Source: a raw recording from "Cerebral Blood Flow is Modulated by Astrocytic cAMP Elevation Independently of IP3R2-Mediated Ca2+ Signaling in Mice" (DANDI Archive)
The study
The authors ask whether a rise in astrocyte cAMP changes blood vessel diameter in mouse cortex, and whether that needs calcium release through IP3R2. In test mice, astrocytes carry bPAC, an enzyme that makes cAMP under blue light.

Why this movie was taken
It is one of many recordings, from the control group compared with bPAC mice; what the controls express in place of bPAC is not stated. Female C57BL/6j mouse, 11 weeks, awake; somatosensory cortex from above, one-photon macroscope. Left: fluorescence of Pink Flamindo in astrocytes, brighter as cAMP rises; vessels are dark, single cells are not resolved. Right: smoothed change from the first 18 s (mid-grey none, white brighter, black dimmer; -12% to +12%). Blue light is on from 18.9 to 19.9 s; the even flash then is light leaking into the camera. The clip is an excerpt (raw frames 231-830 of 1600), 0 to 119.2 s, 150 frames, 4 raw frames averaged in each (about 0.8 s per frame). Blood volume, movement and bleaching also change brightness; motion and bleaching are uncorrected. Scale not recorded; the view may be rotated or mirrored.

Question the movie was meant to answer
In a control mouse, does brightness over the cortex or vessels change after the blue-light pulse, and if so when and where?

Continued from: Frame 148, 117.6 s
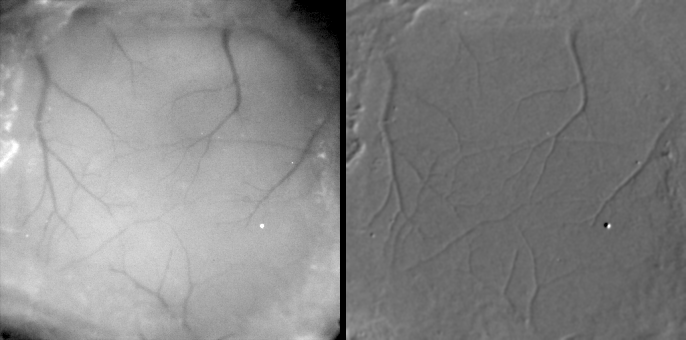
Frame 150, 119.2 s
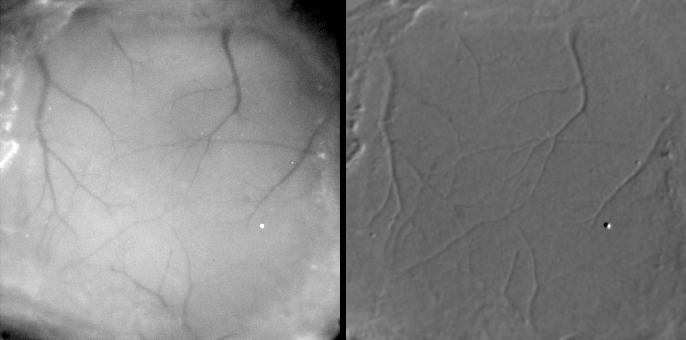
The cortex stays dim while its vessels stop darkening. The tissue sinks slightly further, to about 2.3% below baseline, while the side branches of the large marginal tree and the long oblique branch lose part of their extra darkness by 119.2 s. The tissue has lagged the vessels by about a second in earlier swings, so this fits blood content passing its peak in the surface vessels first; bleaching may add to the dimming, as the same mouse under anaesthesia loses about 0.9% by this time. The trunks and speck keep their paired edges, so the displacement persists.

Over the 99 s after the pulse, this control cortex shows no astrocyte cAMP rise beyond its own 1-2% fluctuations, whereas a bPAC mouse from the same study rises by almost 20% and stays up for over a minute. The light-related brightness largely ended by 20.8 s. The vessel lightening at 23-30 s remains a candidate delayed response: similar swings preceded the pulse, but other awake controls lighten at about the same time. It is the opposite of dilation. One pulse with uncorrected motion and blood absorption could still hide a small cAMP change.

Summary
Astrocytes fill this cortex and wrap its vessels. Pink Flamindo reports their cAMP, while haemoglobin in blood absorbs the glow, so brightness mixes signalling with blood content. Before the pulse, vessels and tissue already fluctuated: both lighter at 8-12 s, darker at 16.0 s. The pulse flooded the camera. Tissue was still 4-8% bright at 20.0 s, patterned like the beam, but lost nearly all of this by 20.8 s and the rest by 21.6 s, partly leftover pulse light and partly a short afterglow, probably sensor photoswitching. Vessels lightened at 23-30 s, most at 26-27 s, with slight brain movement. Between 41.6 and 42.4 s the brain shifted sideways, giving vessels paired edges that persisted. Blood content then appeared to swing repeatedly, every 6-9 s between 46 and 70 s, vessels first and tissue about a second later. Tissue lay 1-2.4% below baseline for most of 63-93 s, recovered at 94.4 s, and ended 2.3% below. No trunk measurably widened or narrowed, and no astrocyte cAMP rise built up.

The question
Yes for brightness, no for cAMP, uncertain for vessels. Cortex-wide excess brightness at 20.0 s, strongest where the flash was strongest, falls to under 1% above baseline by 20.8 s and to the pre-pulse level by 21.6 s. A real cAMP rise should last: in a bPAC mouse from the study, tissue brightens almost 20% and is still about 10% up 40 s later. The only candidate vascular response is the lightening of most vessel trees at 23-30 s, which removes roughly a tenth of trunk contrast without a clear width change. That suggests less blood, not dilation. It resembles the pre-pulse event at 8-11 s and includes slight movement, yet vessel contrast also falls at about 26-30 s in another awake recording of this mouse and in two other awake controls, and not under anaesthesia. A delayed response to the pulse, perhaps through arousal or movement, is plausible but unproven. Later swings have no timing link. One pulse cannot exclude cAMP changes of 1-2%.

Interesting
1. Swings run in sequence: most vessel trees, then tissue about 1 s later, then the thin vessel crossing between two trees about 2 s after the trees (104.0, 114.4 s). Blood passing through the network is likelier than focus, because vessels fade without broadening. Fairly confident in the order, less in the cause or vessel type. Test with two-photon diameter and red-cell flow, arteries and veins identified.

2. Vessels lighten 6-10 s after the pulse in all four awake control recordings examined (three mice). The comparison was made after seeing the event, so moderate confidence. Test with many pulses, sham pulses, shielded eyes, and pupil and movement tracking.

3. Even tissue changes of 1-2% (52.8, 94.4 s) accompany changes in vessel contrast and are nearly absent in the same mouse under anaesthesia, so awake blood flow or movement is likelier than the lamp or cAMP. Fairly confident. Test with a haemoglobin reflectance channel and a cAMP-insensitive sensor.

